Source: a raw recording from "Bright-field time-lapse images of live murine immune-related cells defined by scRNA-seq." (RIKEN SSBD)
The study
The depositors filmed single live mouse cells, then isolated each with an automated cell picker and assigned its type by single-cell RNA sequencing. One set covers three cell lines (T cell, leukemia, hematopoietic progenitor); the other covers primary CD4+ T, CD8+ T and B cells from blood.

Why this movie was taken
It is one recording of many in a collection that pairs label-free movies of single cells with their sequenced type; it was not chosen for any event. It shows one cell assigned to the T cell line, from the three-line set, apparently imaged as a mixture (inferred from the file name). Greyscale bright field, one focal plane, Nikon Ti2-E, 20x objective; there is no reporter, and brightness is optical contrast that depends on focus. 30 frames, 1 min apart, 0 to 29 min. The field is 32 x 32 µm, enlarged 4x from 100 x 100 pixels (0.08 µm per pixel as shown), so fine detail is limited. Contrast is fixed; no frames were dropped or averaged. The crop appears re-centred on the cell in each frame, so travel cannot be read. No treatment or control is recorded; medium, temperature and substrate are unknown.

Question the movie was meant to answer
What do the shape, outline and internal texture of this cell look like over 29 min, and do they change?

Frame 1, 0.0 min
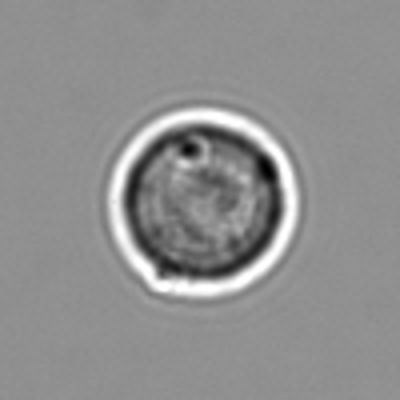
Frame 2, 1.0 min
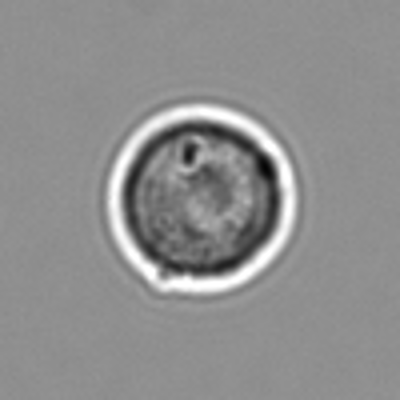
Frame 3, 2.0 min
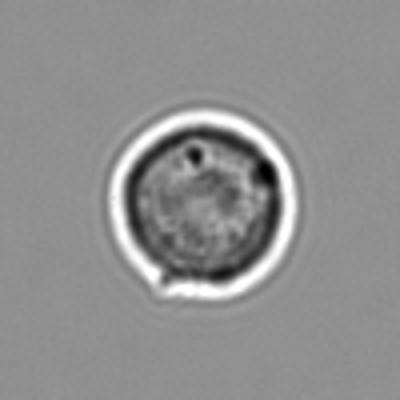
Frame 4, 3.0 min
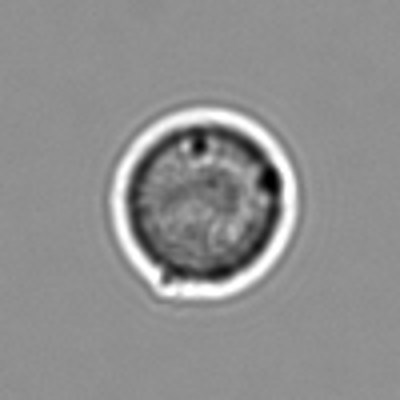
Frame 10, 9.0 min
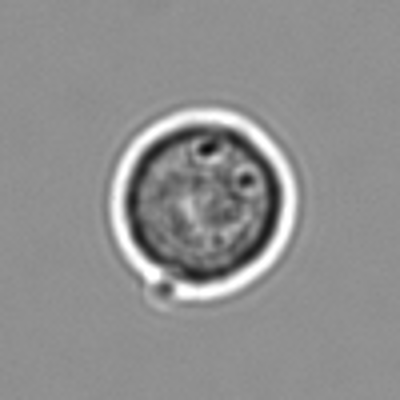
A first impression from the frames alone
The lower refractive body comes closer to the surface knob than rigid rolling of the cell should allow, so it probably moves through the cytoplasm. The notes leave open whether the inward drift of this body is transport or roll in depth. Geometry can help decide. Measured by eye on the sheets, the projected body-to-knob distance is about 11.6 µm at 0 min, about 9.4 µm at 15-16 min and about 8 to 8.5 µm by 21-24 min. If both rode on a rigid cell, their true distance could never be below 11.6 µm. At 16 min the body would then have to sit more than about 6.5 µm above or below the knob, and more by 21 min. The cell radius is only about 6.3 µm, and the knob stays on the rim, so near the equatorial plane. The body is also sharp and dark at 14-16 min, which argues against such a depth. So either the body really travelled several micrometres relative to the surface, or the knob slides over the surface. A centripetal move from cortex towards cell centre would fit dynein-driven traffic of a late endosome, lysosome or lipid droplet, but the motor is a guess.

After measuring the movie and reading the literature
Cell rolling may explain a dark body's drift
In one round T-line cell (1 of 6 movies looked at), a dark body seems to move from the edge to the middle, but one flat view cannot tell whether it crossed the cell or the cell rolled and carried it over the top or underneath.

What cannot be run comes first: there is no z-stack, organelle label, membrane label or motor inhibition. Depth, identity and mechanism are therefore untested, and everything below concerns one body in one cell. None of the five other movies opened (0 of 5) offers a usable knob and body pair.

The first reader saw a dark body drift inward from the right flank of a round T-line cell, and argued that it came nearer to a surface knob on the opposite lower edge than a rolling rigid cell could allow. The drift is real: from 0.92 to about 0.1-0.25 of the cell radius, while projected distance to the knob falls from 12.5 to 9.5 µm at 15 min and 8.4 µm at 20 min.

The geometric argument does not settle the matter. It rests on the knob staying equatorial. Until about 7 min the knob lies within the bright halo and from about 9 min outside it, so its height may change. With height free, one rotation fits body and knob in 30 of 30 frames, 0.16-0.22 µm rms and at worst 0.75 µm. With the knob tightly equatorial, the fit fails (chi2 343, up to 1.6 µm), so the reader would be right if that height were shown. Nor can the pair distinguish the stories: the real misfit is 44, within both simulated rolling (32-61) and simulated midplane transport (42-91; 12 runs each).

Several measurements speak against strictly rigid rolling. The two bodies do not share one rotation (chi2 185, against 18-46 in rolling simulations); omitting frames where the upper body looks double leaves 100, and omitting also the first five leaves 29 on about 15 degrees of freedom. The upper body moves in and then out while the lower keeps moving in. Interior texture turns about 27 degrees in 0-6 min while the knob stays put (-3 degrees), and the fitted rotation does not follow the texture (r 0.10). Thus contents and knob probably move relative to each other, but which moved, and whether the body crossed the centre, is not shown.

Projection of three dimensions onto one focal plane could itself have produced the apparent inward journey. Re-centring was removed by the fitted outline; no averaging was done; early positions beside the dark rim are the least sure. Sharpness at 14 min cannot help without the focal height.

My reading is out-of-plane turning plus shuffling of contents, about 45%; true cortex-to-centre travel is about 25%, and dynein is a guess. The nearest paper opened uses granules that turn with a rolling blood cell (PMC5349612); motor-driven lysosome traffic is also known (PMC9452499). The record has no paper text. Nothing new in mechanism is left.

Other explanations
1. B truly travels several micrometres from cortex to cell centre (the first reader's claim), about 25%. For: simulated midplane transport gives B-K chi2 42-91, including the real 44; A-B and texture-knob results show contents moving relative to each other; if the knob is equatorial, rigid rolling fails (343). Against: nothing requires it; about 5 µm in 24 min is 0.2 µm/min net, far below dynein runs of about 1 µm/s (established knowledge), though 1-min sampling would miss short runs and pauses.
2. B slides around the cortex or nucleus to a cell face without reaching the centre, about 20%. For: explains the non-rigidity and B over the dark region. Against: same projection as rolling or transport, so it cannot be isolated.
3. The knob slides, or is a growing bleb, and is no fixed landmark. It can accompany any of the above. For: interior turns without it at 0-6 min; its angle varies 103-119 degrees and its look changes at 8-10 min. It cannot alone explain B's drift relative to the outline.
4. Tracking or drift artefact for the approach itself, about 5%. The fitted centre removes drift and the 5 µm trend exceeds sub-micrometre errors; the weak point is 0-4 min, when B merges with the dark rim.
The remaining 5% is mixtures or causes not considered.

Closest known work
Nearest opened: PMC5349612 (passages), intracellular granules in HL-60 leukemia cells used as markers that rotate with the rolling cell, 'approximately immobile' over about 30 s. Same: bodies inside a round blood cell read out cell rotation. Different: dark field, shear flow, seconds rather than 30 min, no claim of traffic.
PMC9452499 (passages opened): commentary that lysosomes move to the cell centre by dynein and outward by kinesin. Same: cortex-to-centre organelle motion is established. Different: known organelle and adaptors; here neither organelle nor motor is known.
PMC8938454 (not opened, listing): RUFY3 and dynein in lysosome positioning. PMC5323858 (not opened, listing): 3D label-free imaging by rotating suspended cells.
Left as new: no mechanism; only one unlabelled, ambiguous track.

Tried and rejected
Minima on raw frames lost the bodies in the dark rim and the outline fit failed in some late frames; redone with a bounded, trimmed circle fit and flattened background. Seeds were placed by eye, and four A positions and 16 K positions were overridden by hand or from a check minima. A check failed on a missing module.
Sharpness as depth: B's core contrast is -44 to -64 at 8-10 min, -127 at 14 min and -52 at 29 min. A pass through focus is suggested, but the focal plane's height is unknown, so 'sharp means equatorial' was not accepted. If the focal plane were equatorial, this would favour the first reader.
Texture rotation was first taken as support for turning; compared with the knob and the fit it counts against rigid rolling.
First simulations (2 repeats) seemed to place the real pair between the two models; 12 repeats show overlapping ranges.

